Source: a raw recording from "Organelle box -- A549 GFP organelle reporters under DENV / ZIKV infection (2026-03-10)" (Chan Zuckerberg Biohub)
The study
Live A549 human lung adenocarcinoma cells, each well carrying one GFP-tagged marker (NPM1, H2BC21, ACTB, SLC3A2 or G3BP1), were imaged in 3D every 6 h on a spinning-disk confocal in two uninfected wells, one Dengue-infected and one Zika-infected.

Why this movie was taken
It is one uninfected control field (well B3) of the ACTB set, which has 31 control, 16 Dengue and 15 Zika fields; it was not chosen for what it shows. Left: GFP-tagged ACTB, an actin cytoskeleton marker, as a maximum projection that may not span the whole cell depth; gamma 0.7, fixed contrast, and the brightest parts can saturate. Right: label-free phase reconstructed from brightfield, one plane. Virtual-stain channels are not shown, and no channel reports infection. There are four frames, at 0, 6, 12 and 18 h after the first; in infected wells filming began a few hours after virus was added, dose not given. Scale 0.353 µm per pixel. Cells can move, divide or detach unseen between frames. Bleaching, drift and focus are uncorrected. Fields of one well may overlap and are not independent replicates.

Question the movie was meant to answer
How do the actin reporter and the shape, number and position of cells look over 18 h without virus, for comparison with infected wells?

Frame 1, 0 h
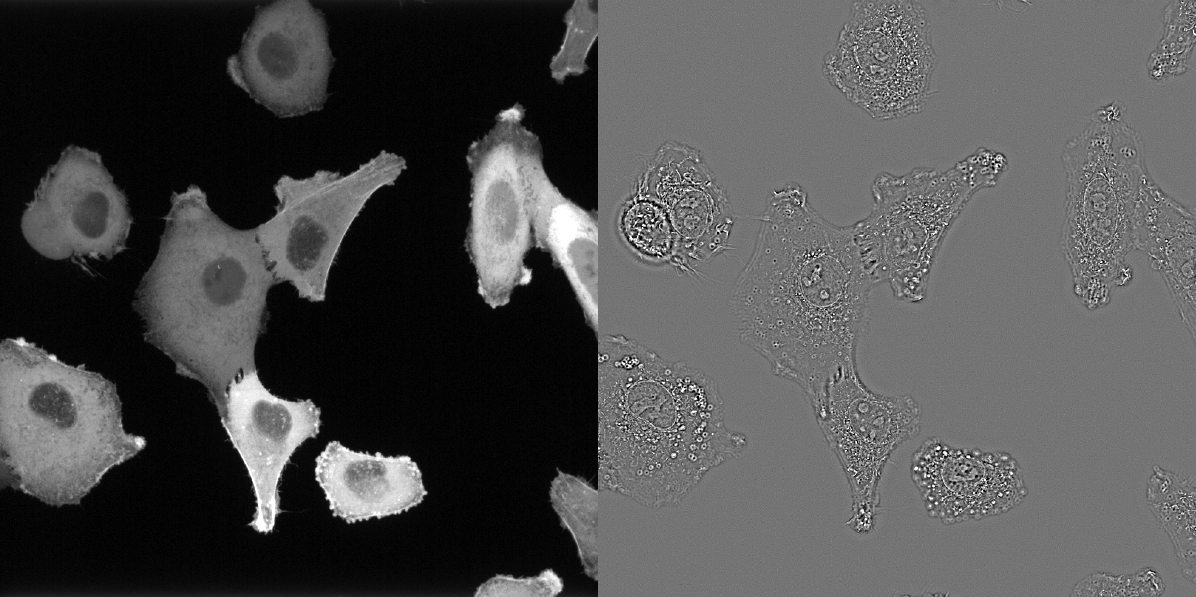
These A549 lung epithelial cells are spread sparsely, with plenty of bare substrate to move and divide into. Actin cycles between soluble monomers and filaments: polymerisation pushes edges outward, while myosin-loaded bundles pull against adhesions. ACTB-GFP reports both pools, so the even cytoplasmic haze is probably largely monomer, with filaments standing out where they bundle or crowd. The nuclei exclude much of the reporter and appear darker, and phase shows nucleoli inside several of them.

Cells are in different mechanical states. One elongated cell carries parallel stress fibres into a long arm and a bright, inward-curving free edge, as expected of a cell under tension between anchored ends. Others are broad, with short spikes and ruffles around their margins, and bright tips suggest local actin-rich protrusions or retracting ends. Three cells form a chain, joined by toothed contacts with small gaps, which suggests partial adhesion. Reporter level differs severalfold between neighbours, through expression, thickness or both, so brightness alone cannot measure filament content.

At the left, a round, refractile body with weak, smooth ACTB signal abuts a spread cell; it could be a mitotic, loosely attached or dying cell. Without virus, the next 18 h show how much shape, number and position vary anyway.

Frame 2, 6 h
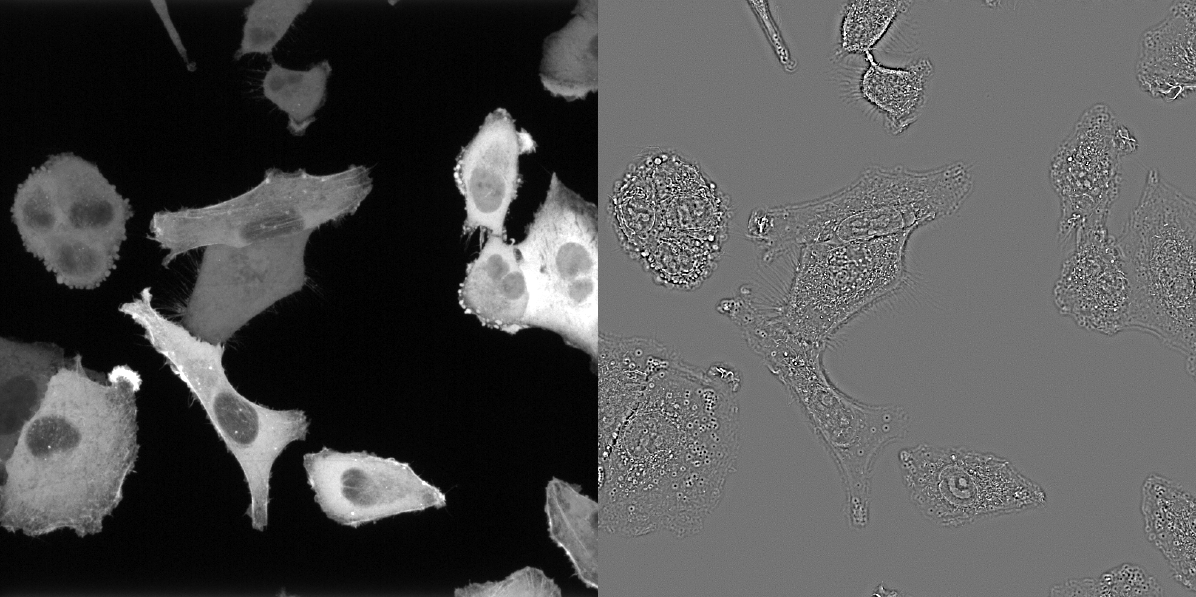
The broad cell of the central chain is probably in early mitosis. Its large dark nucleus of 0 h has lost its outline; in its place lie irregular patches that exclude ACTB and clumped bodies in phase, as condensed chromosomes would look in prometaphase after nuclear envelope breakdown. Its visible footprint has roughly halved, from about 2,200 to 1,050 µm² (part may lie under its neighbour), and fine retraction fibres mark where the margin stood. In other cells, focal adhesions are dismantled at mitotic entry, letting the margin withdraw while retraction fibres keep some anchorage (PMC9106588). The cell is still angular, so rounding is incomplete.

The cell with stress fibres has lengthened and overlaps it, parallel bundles crossing its own nucleus. The brighter third cell has extended a long arm past it.

Where one dim cell lay at the top, two smaller cells of similar ACTB level are joined by a narrow neck, most simply daughters of an unseen division. At the right, two cells linked by a thin neck may be another such pair, although the lower has two nuclear profiles and migration could also explain them.

The refractile body at the left is gone; one blebbing outline now encloses three nuclear shadows, a faint border already setting one apart. Division of the body beside its neighbour is the simplest reading; fusion or failed cytokinesis is not excluded. Blebs also occur during spreading, cytokinesis and apoptosis (PMC6391022), and these intact nuclei argue against death.

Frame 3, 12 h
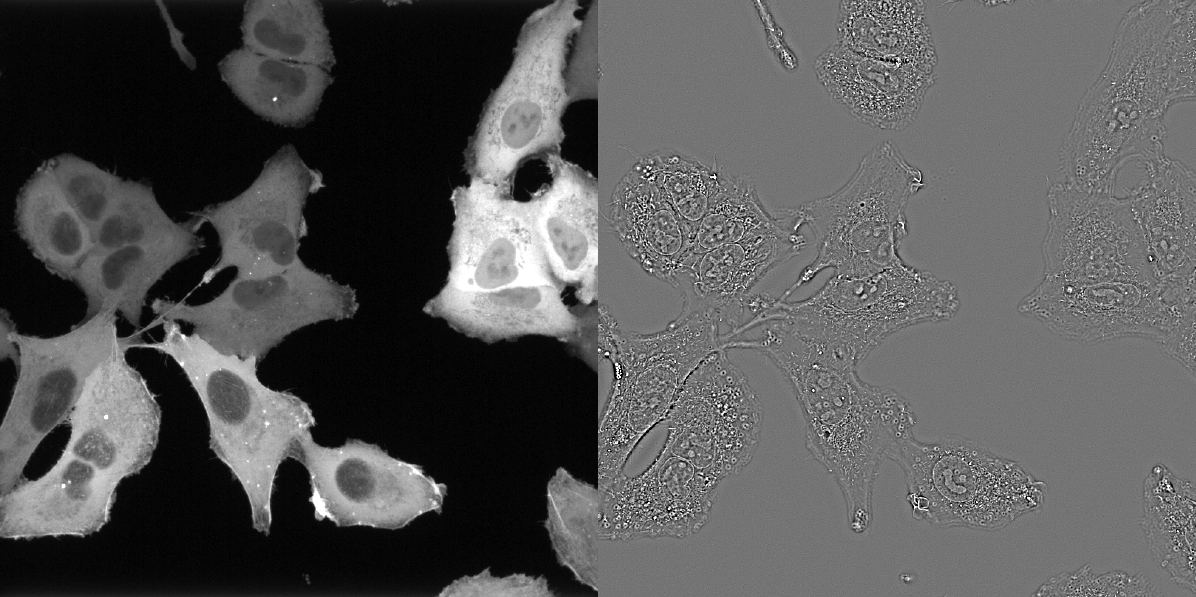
The cells are spreading onto the substrate and joining into clusters, several now looking like pairs of sisters. In the centre, two flat, dim cells lie together where the contracted cell was at 6 h. They match that cell in reporter level, and their nuclei keep about half the cytoplasmic signal, as its nucleus did at 0 h, so they are most simply its daughters after mitosis.

The neighbour with stress fibres was brighter, with a more strongly excluding nucleus (about 0.3 at 0 h). A cell of similar brightness, with faint fibres over its nucleus, now lies in the lower-left group. It is probably the same cell, having travelled about 100 µm, near 16 µm/h, so the bundles left with it and need not have been dismantled in place. The thin strand with a swelling that runs from the central pair toward it may be its stretched tail; a late division bridge is less likely but possible.

The bright lower-left cell, with one visible nucleus at 6 h, now shows two lobed, abutting nuclei with equal ACTB around them: a recent division or a binucleate cell.

The top pair supports the division reading: both cells have spread from small, tethered shapes and press along a straight border. At the right, marginal blebs have disappeared and the bright cells form broad, overlapping sheets around a gap. The left cluster has also lost its blebs and shows four nuclei with borders between some, which favours tightly packed cells over fusion. The lower-right cell now touches its neighbour.

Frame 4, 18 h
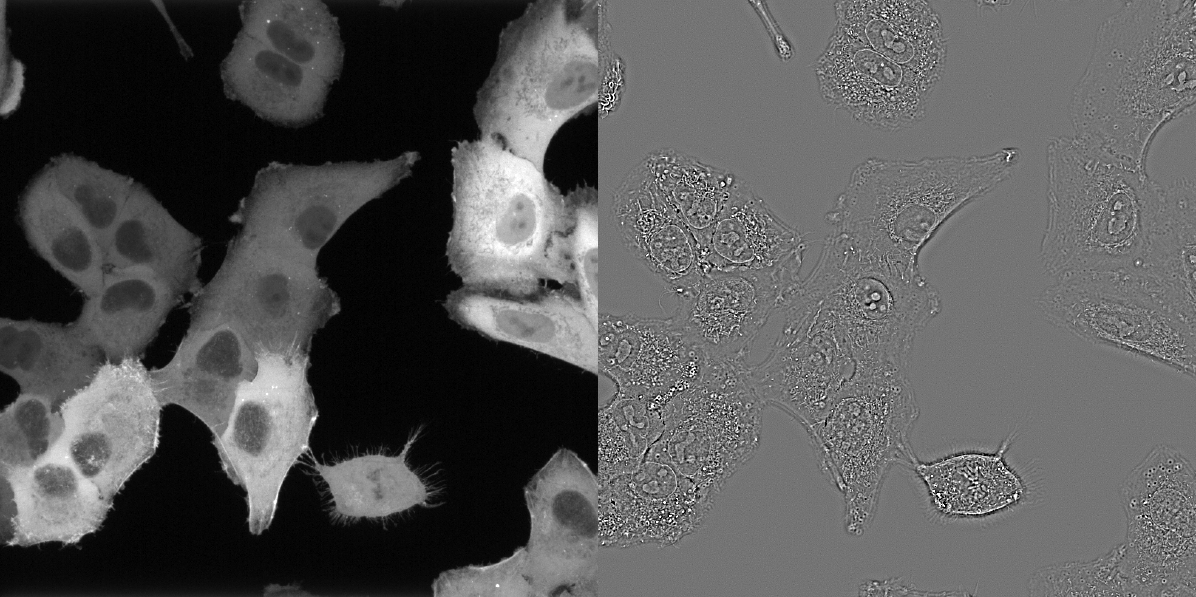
The lower-right cell has entered mitosis. At 12 h it was flat with a dark, actin-excluding nucleus; now its body is compact and refractile, its footprint down from about 1,000 to 600 µm², the nuclear outline is gone, and a narrow, irregular dark bar crosses its middle, most likely chromosomes aligned at metaphase. After nuclear envelope breakdown, soluble ACTB would fill the former nuclear space except where chromatin excludes it. Known mitotic rounding combines cortical actomyosin tension with osmotic pressure; the radiating actin-rich retraction fibres probably keep it anchored, and some still reach its neighbour.

The central cells now form a continuous column, the upper dim sister drawn into a long arm with a concave edge. A third cell has joined below the dim pair. Its brighter cytoplasm and strongly excluding nucleus match the intermediate cell of the lower-left group rather than the pair, so arrival from that side is more likely than division within the column; a similar cell also remains in that group, so the two could be its daughters. The strand has gone, its origin unresolved.

The right-hand cells have partly separated, leaving ragged margins and a cleft.

The top pair stays as two cells: their nuclei now abut, but a short border and notches in the outline remain on either side, so the contact has tightened or overlapped. The two nuclei of the bright lower-left pair have rounded, with part of a border between them, which favours two cells. The four-nucleus cluster persists.

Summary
ACTB shifts between soluble monomer and filaments that push edges outward or, with myosin, pull on adhesions, so these A549 cells keep changing shape without virus. At 0 h they were sparse, and one carried stress fibres. By 6 h its broad neighbour had lost its nuclear outline and drawn in on retraction fibres, probably in prometaphase, and the single top cell had become two, most simply by division. By 12 h two dim cells matching the broad cell lay in its place, most simply its daughters. The stress-fibre cell had probably migrated to the lower-left group, where a bright cell now had two nuclei. At 18 h the lower-right cell was compact and lacked a nuclear outline, with a dark central bar that was probably aligned chromosomes.

The left group went from one spread cell plus a round body to three nuclei at 6 h and four from 12 h. The body was therefore probably a mitotic cell yielding two daughters, with another division or arrival later. Visible nuclei roughly doubled, through division and probably entry across the field edges.

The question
The movie answers this partly. ACTB remained mostly diffuse and actin-excluding nuclei remained visible in non-mitotic cells, while fibres, ruffles and spikes came and went. Brightness differed severalfold between cells at every time, so it is a poor baseline for filament content. Shape ranged from elongated to broad, with rounding or contraction at 0, 6 and 18 h that mostly fits mitosis, and blebs at 6 h that had largely gone by 12 h. Nuclei increased, cells covered about 30% of the field at first and 48% at the end, and scattered cells gathered into groups. No cell was clearly seen to die, but losses between frames could be missed. One field at 6 h intervals gives neither division rates nor certain tracks, and any difference from infected wells needs those wells.

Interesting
1. The mitotic cells stayed partly spread: the probable prometaphase cell at 6 h was angular, and the metaphase cell at 18 h kept many retraction fibres, while mitotic cells in another field of this well look rounder. This may reflect mitotic stage or slow adhesion loss, which in other cells involves kindlin degradation (PMC9106588). Imaging every 5 min with a chromatin marker and an adhesion marker would separate them.

2. Parallel fibres crossed the nucleus of a lengthened cell at 6 h, and only faint ones crossed that of its likely successor about 100 µm away at 12 h. They may be a perinuclear actin cap that flattens the nucleus under tension. The identity is probable, the cap a guess. Z-stacks, faster imaging and mild ROCK inhibition would test it.

3. Round, refractile bodies crowd the lower-left cell at 0 and 6 h, more than most neighbours. They could be lipid droplets, lamellar bodies (A549 cells resemble type II alveolar cells) or vacuoles; their identity is uncertain. BODIPY and LysoTracker staining would distinguish them, usefully before attributing such bodies to flavivirus infection.

